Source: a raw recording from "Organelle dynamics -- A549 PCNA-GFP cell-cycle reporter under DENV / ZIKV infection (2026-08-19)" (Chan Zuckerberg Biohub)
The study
Live A549 human lung adenocarcinoma cells with endogenously tagged PCNA-GFP, a reporter of S-phase replication foci, were filmed uninfected or infected with Dengue or Zika virus at MOI 5 (70,000 cells seeded per well). Imaging was in 3D on the mantis correlative label-free and light-sheet microscope, 25 fields per condition.

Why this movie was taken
It is one field of the uninfected control, well B2, for comparison with the Dengue (B3) and Zika (B4) wells. It was not chosen for any event and may be uneventful. Left panel: PCNA fluorescence in white. Right panel: label-free phase of the same field, one plane. There are 67 frames, 30 min apart, from 5 h to 38 h after the other wells were infected; 0.227 µm per pixel. The fluorescence is a projection that may not span the cells' whole depth, reduced in size and shown at gamma 0.55 with fixed contrast; the brightest parts can saturate. Bleaching, drift and focus are uncorrected. No channel reports infection, and the virtual-stain channels are not shown. Fields of one well can overlap, so they are not independent replicates.

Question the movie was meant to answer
How do the PCNA signal and the appearance of cells in this field behave over 33 h without virus?

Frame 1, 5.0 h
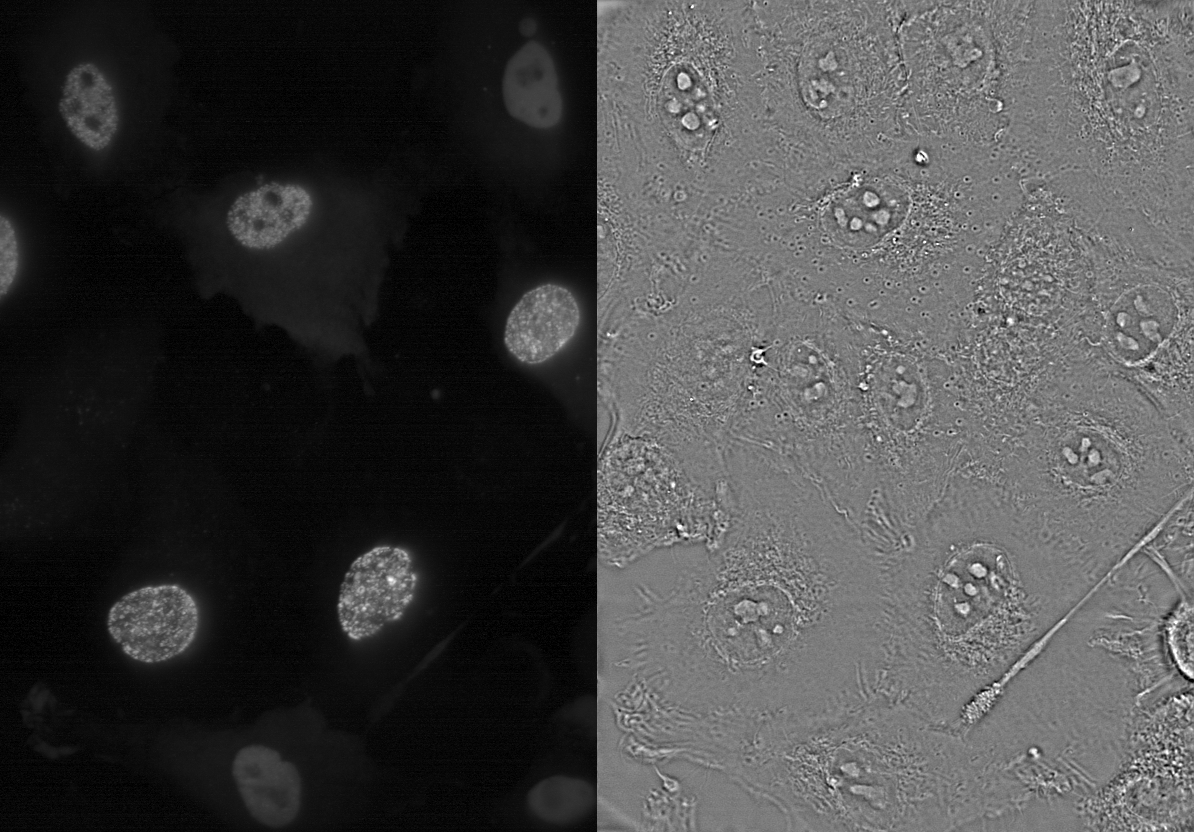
These A549 cells form a spread, proliferating epithelial layer, and PCNA-GFP reports where each labelled cell stands in DNA replication. PCNA is the sliding clamp that encircles DNA and holds polymerases and repair factors on it. From other work, it is diffuse in G1 and G2 and gathers into foci in S phase: fine and scattered early, at the nuclear and nucleolar edges in mid S, and in fewer, larger clusters late, as heterochromatin is copied. S phase typically lasts 8 to 10 h, so 33 h could cover a full cycle and gives the virus-free baseline for the Dengue and Zika wells.

The cells are unsynchronised. Two upper nuclei carry fine foci around PCNA-free nucleoli, suggesting early S. The right-hand and lower-left nuclei also outline their rims, suggesting mid S, while the lower-central one has coarser foci and a bright cluster, probably mid to late S. Three nuclei, one at the top right and two along the bottom, are dimmer and diffuse, so in G1 or G2, which one frame cannot separate. Several cells with clear nuclei and nucleoli in phase show no detectable PCNA, probably because the tagged population is mixed; they cannot be staged.

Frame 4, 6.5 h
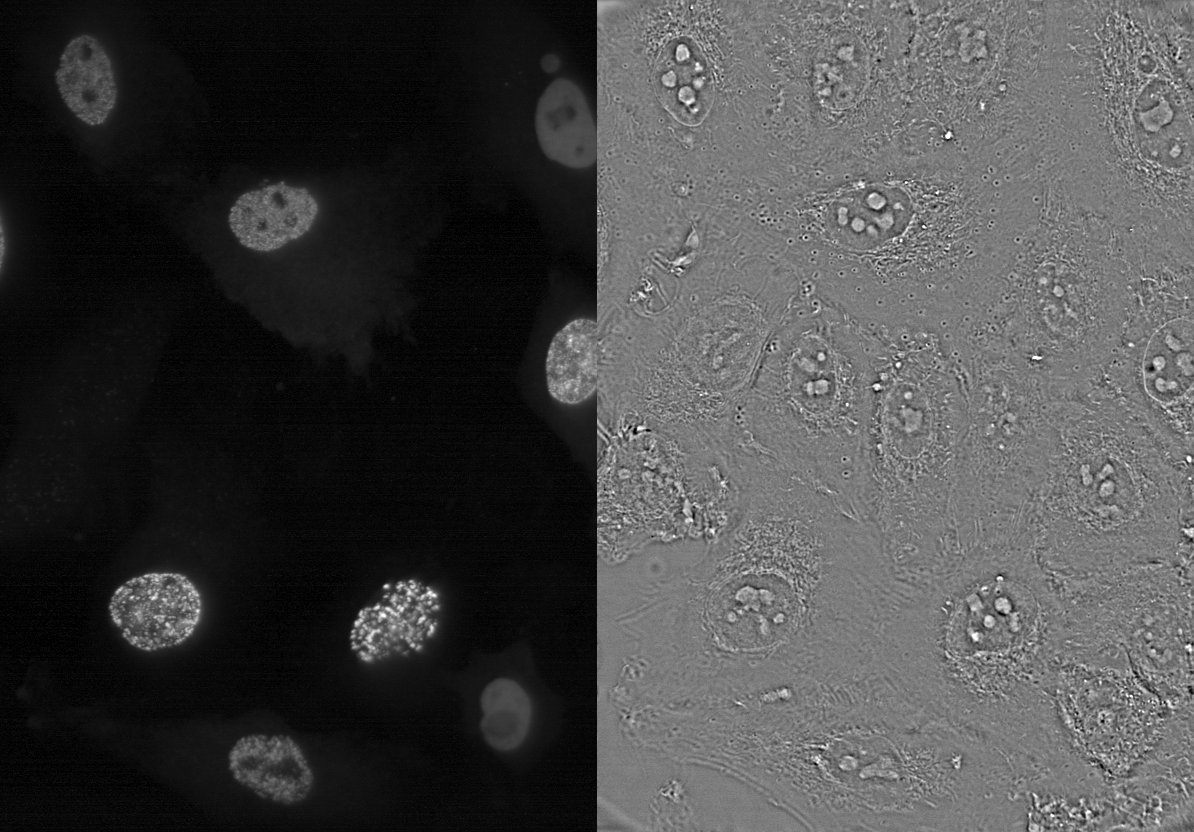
Replication advances at different points in several cells at once. The bottom-central nucleus was diffuse at 5.0 h but carries PCNA foci by 5.5 h and keeps them through 6.5 h. This is best read as entry into S phase, with clamps loading onto newly fired origins, so it was probably late G1 rather than G2.

The lower-central cell moves further into S: within 1.5 h its mixed fine and coarse foci become brighter, larger and more separate, with darker nucleoplasm between them. That supports the earlier mid-to-late reading. Replication has probably shifted to late-replicating heterochromatin as new origins fire there, rather than the foci themselves travelling. Its lower-left neighbour coarsens more modestly, while the two upper nuclei keep fine, early-type foci.

The layer is also motile. A cell to the right withdraws its long process by 6.5 h, probably a trailing tail, and the lower-right cell migrates inward with its PCNA still diffuse, so its phase remains unresolved.

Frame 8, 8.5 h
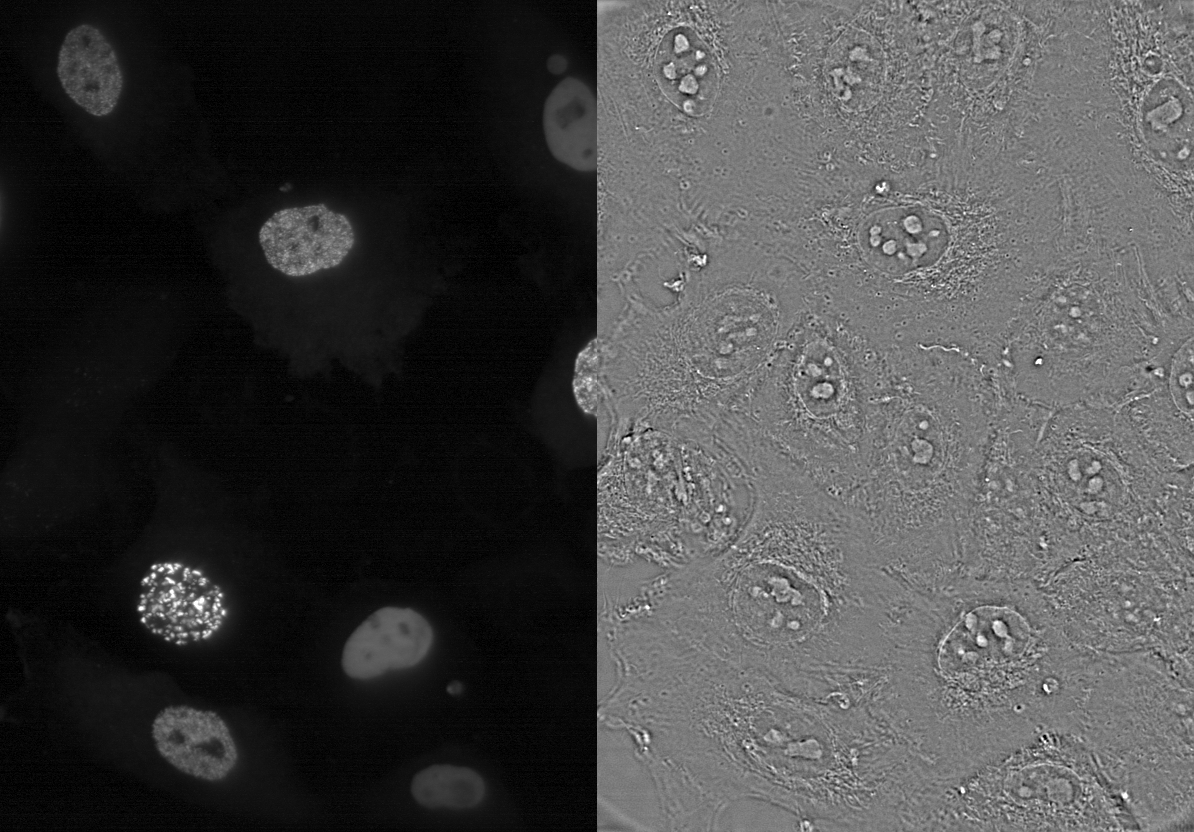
The lower-central cell completes bulk DNA replication and enters G2. Its clustered PCNA foci persist at 7.0 h, but by 7.5 h PCNA is almost uniform through the nucleus outside the nucleoli, and it stays so through 8.5 h. As the last late-replicating regions are finished, clamps are probably unloaded, in other work mainly by the ATAD5 complex, and rejoin the freely diffusing pool. The intact nucleus, still with nucleoli in phase, shows release of PCNA rather than mitosis or loss of the protein. This cell can be called G2 because its history is known.

Its lower-left neighbour follows, its foci growing brighter, larger and more separate by 8.5 h, now a late-S pattern. The bottom-central cell keeps fine foci, consistent with its recent S entry, as do the two upper nuclei.

The lower-right cell reverses and migrates away, still diffuse. A small PCNA-containing body remains behind, possibly a fragment pinched from its retracting tail.

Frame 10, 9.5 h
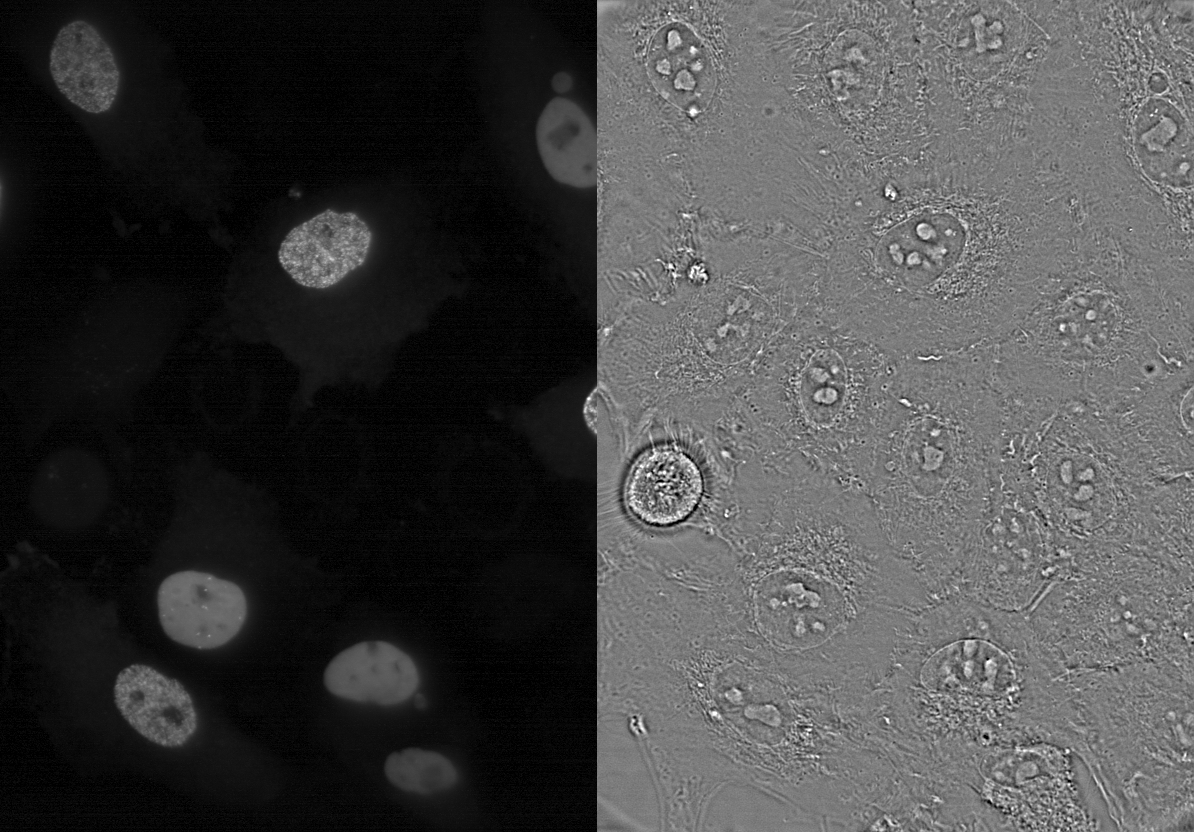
The second late-S cell, the lower-left neighbour, now finishes replication, and the intermediate stage is visible this time. Large PCNA clusters fill its nucleus at 8.5 h. By 9.0 h they are fewer, with a brighter nucleoplasm between them, and by 9.5 h PCNA is nearly uniform outside the nucleoli, apart from a few small foci. The nucleoplasm brightens as foci disappear, which supports clamps returning to the soluble pool rather than being degraded. The leftover points are probably the last late-replicating regions, so the cell is at the S/G2 boundary.

At the left edge, a cell contracts at 9.0 h and is spherical by 9.5 h, tethered by thin retraction fibres. Its faint PCNA fills the round body, consistent with mitotic rounding after nuclear envelope breakdown. No chromosome plate is resolved, so detachment or death remains possible until it divides or fails to.

The bottom-central and upper cells keep S-phase foci. The lower-right cell contracts sharply at 9.0 h, then partly respreads as it moves back inward, its PCNA still diffuse.

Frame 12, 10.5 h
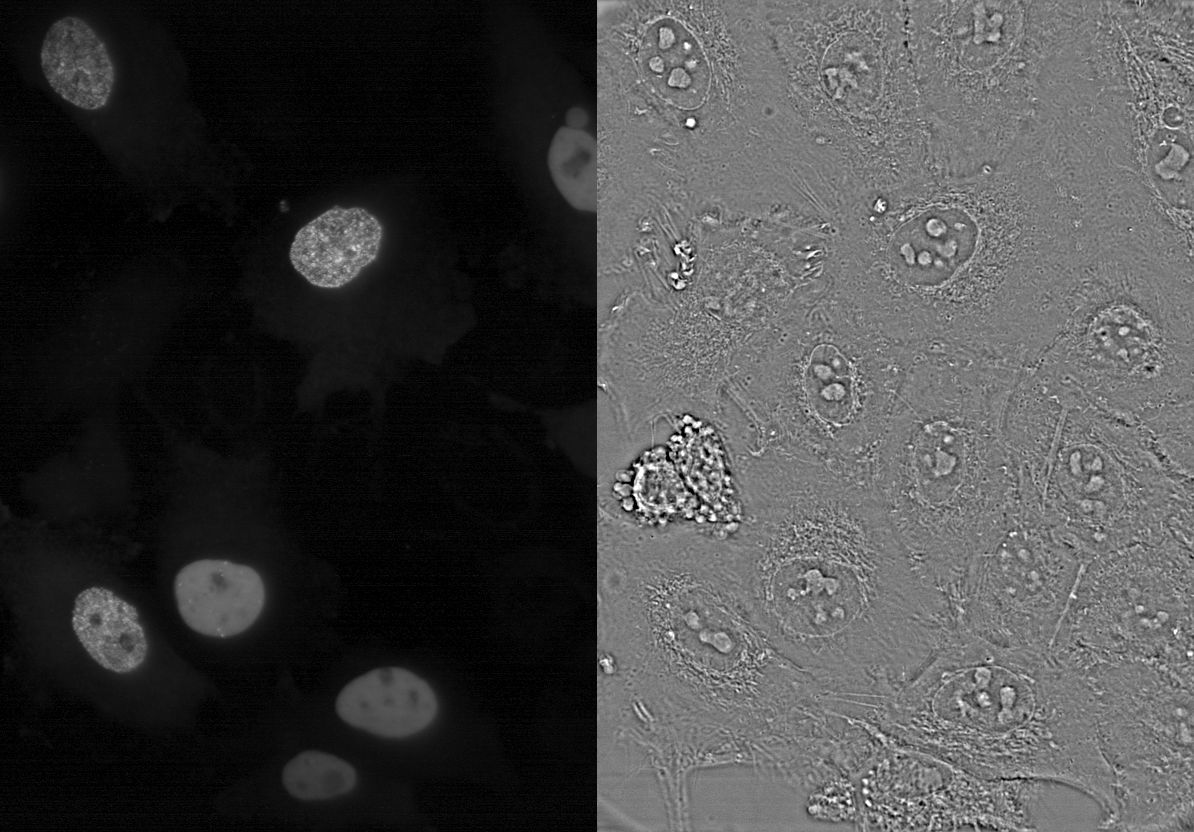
The rounded cell at the left edge divides, which settles the earlier uncertainty: it was in mitosis, not dying or detaching. By 10.0 h two small, adjoining cells have replaced it, each with faint PCNA, so the cleavage furrow ingressed within about 30 min. By 10.5 h the daughters are flattening and covered in blebs, probably because cortical contractility is still high while adhesions re-form. Their weak PCNA is not yet visibly concentrated in nuclei, so nuclear import cannot be timed here.

The lower-left neighbour ends S phase gradually. A few points of PCNA, several at the nuclear rim, persist through 10.0 h and are fainter and sparser at 10.5 h, consistent with the last peripheral heterochromatin being copied after bulk replication. The previously identified G2 cell remains uniform and has not rounded, about 3 h after losing its foci.

The bottom-central cell migrates toward the left edge while keeping its replication foci, so movement does not require a pause in S phase. In the central upper nucleus, brighter patches now join the fine foci, suggesting progress toward mid S.

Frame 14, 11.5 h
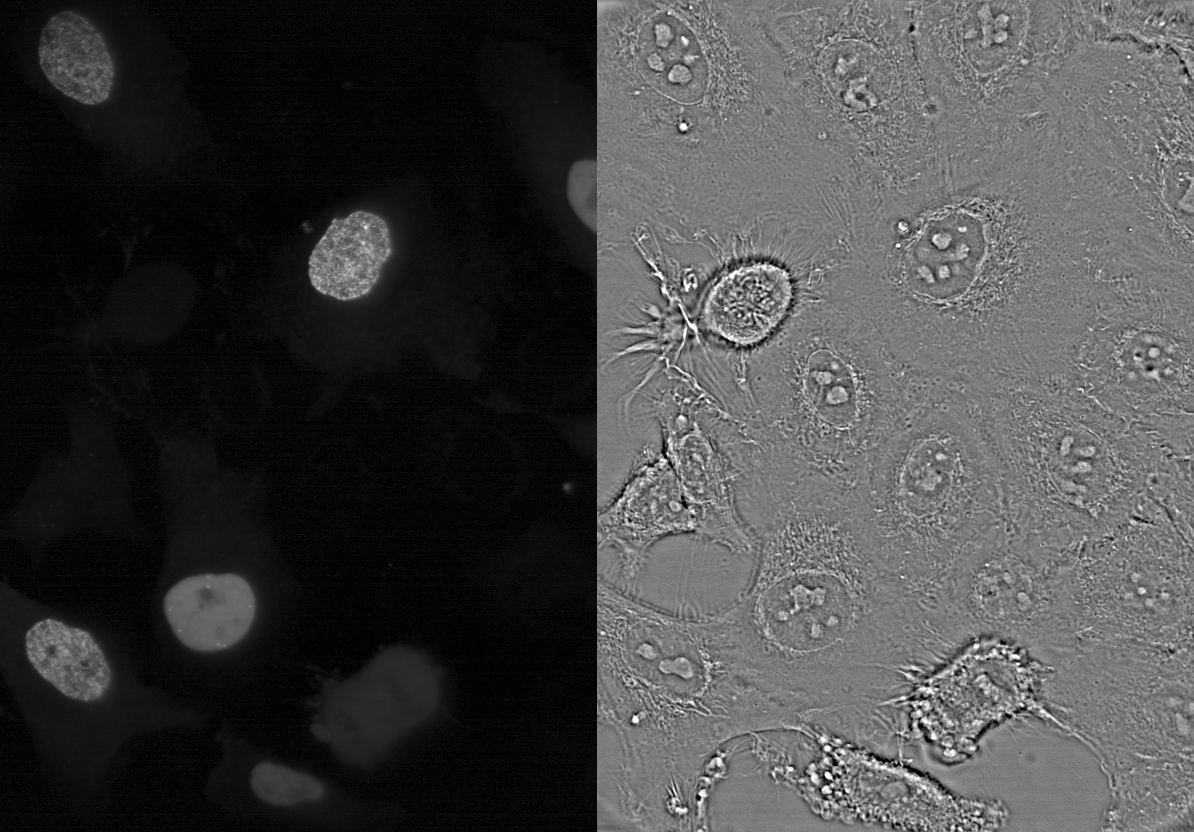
The lower-central cell leaves G2 and enters mitosis. Its PCNA is confined to an intact nucleus with clear nucleoli at 10.5 h, but by 11.0 h it fills the whole cell body and the nucleus and nucleoli are no longer distinct. Nuclear envelope breakdown, probably triggered by CDK1-cyclin B, would let unbound PCNA mix with the cytoplasm like this. Since its foci vanished by 7.5 h, G2 lasted roughly 3 to 4 h. By 11.5 h the cell has contracted, blebbed and left retraction fibres; its dimmer PCNA could reflect thickening out of focus as well as dilution. Division is not yet visible.

A weakly labelled cell near the left edge, still spread at 11.0 h, is rounded on retraction fibres by 11.5 h, with faint PCNA throughout, so it is probably mitotic too. Below it, the earlier daughters lose most of their blebs and respread by 11.5 h.

The lower-left neighbour still keeps a few rim foci 2 h after its bulk foci dispersed, so its S/G2 transition is drawn out.

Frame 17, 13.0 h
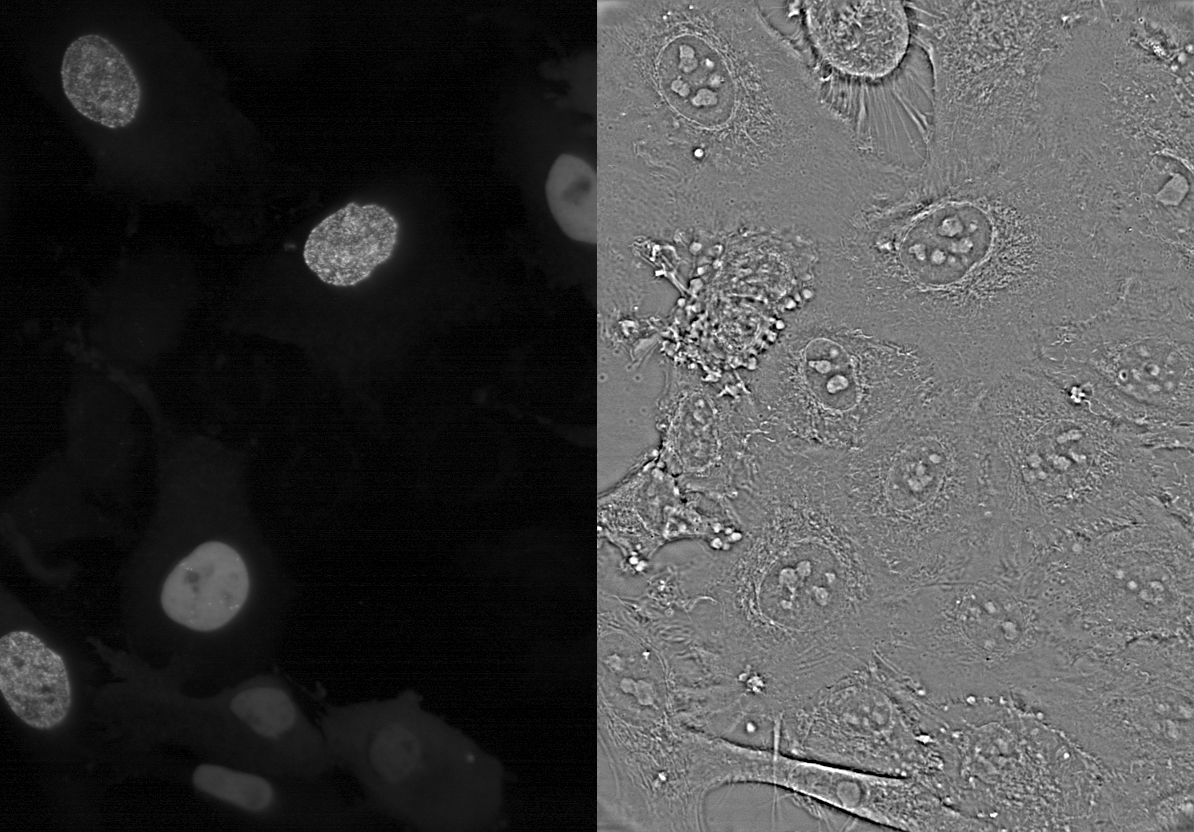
The lower-central cell completes mitosis and its daughters rebuild nuclei. By 12.0 h two adjoining cells have replaced it, each with only a faint central concentration of PCNA; by 12.5 h both nuclei are distinct, and by 13.0 h they stand out further, most clearly in the left daughter. This is best read as importin-driven uptake of PCNA after the envelope reseals, not as new replication, since no foci appear. PCNA was thus excluded from a defined nucleus for roughly 1 to 1.5 h, and both daughters start G1 with it diffuse.

The weakly labelled left-edge cell also divides by 12.0 h, confirming mitosis; its blebbing daughters respread by 13.0 h. An unlabelled cell at the top loses distinct nucleoli by 12.5 h and is rounded on retraction fibres by 13.0 h, probably entering mitosis.

The lower-left neighbour keeps a few PCNA points 3.5 h after its bulk foci dispersed. These could be slow late replication or repair sites, so its G2 entry cannot be timed exactly.

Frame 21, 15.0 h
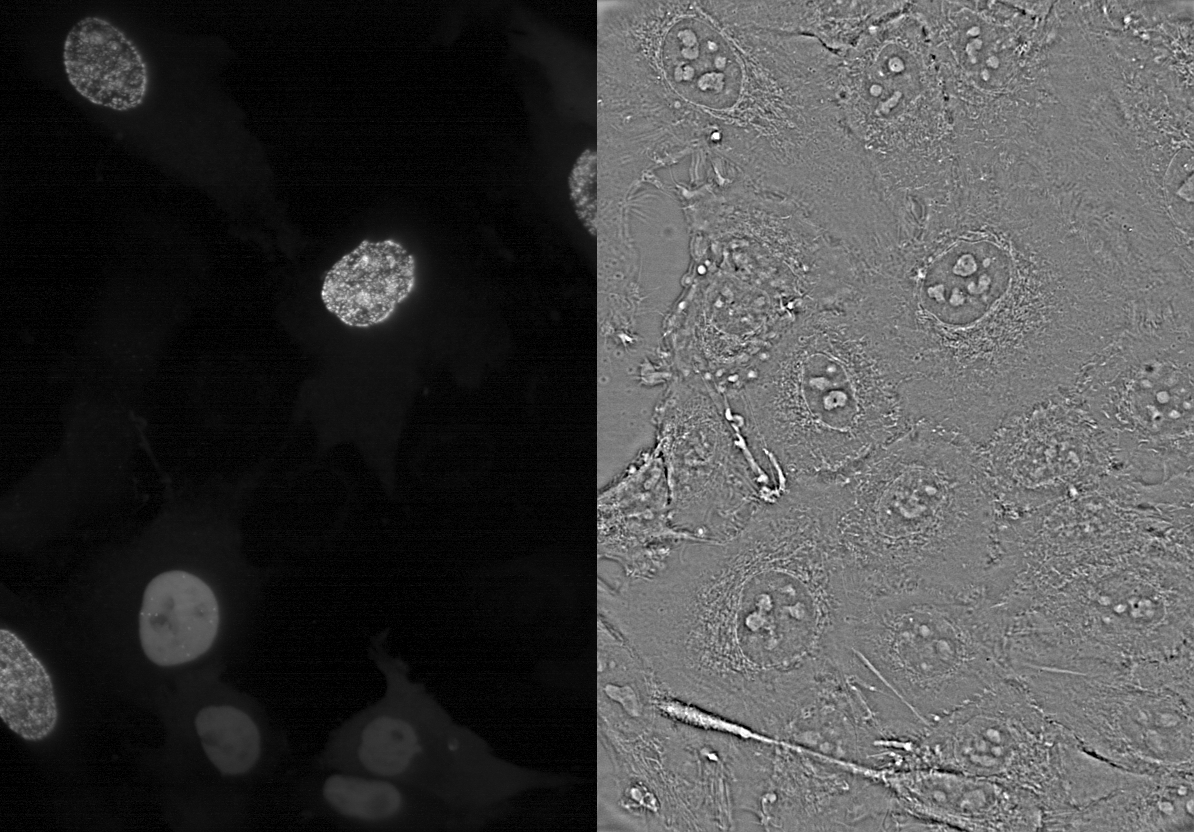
The central upper cell passes from early into mid S phase. Its fine PCNA foci give way to larger, brighter clusters and a strongly outlined nuclear rim by 14.5 to 15.0 h, probably as replication shifts toward peripheral and perinucleolar heterochromatin. The upper-left cell coarsens more modestly. Both have replicated for at least 10 h with late S still ahead, so their S phase will exceed the typical 8 to 10 h quoted earlier. The right-edge nucleus, diffuse through 13.5 h, carries clear foci by 14.5 h, consistent with S entry, though it is cut off by the field edge.

An unlabelled cell right of centre goes through mitosis: its nucleoli fade at 13.5 h, it rounds with a central band, probably the metaphase plate, at 14.0 h, splits by 14.5 h and respreads by 15.0 h. The top rounded cell also divides, and its daughters have nucleoli by 14.5 h.

The lower-central daughters accumulate more nuclear PCNA without foci, as expected in G1. Their lower-left neighbour's few persistent points, now 5.5 h after bulk replication, make repair sites a stronger possibility.

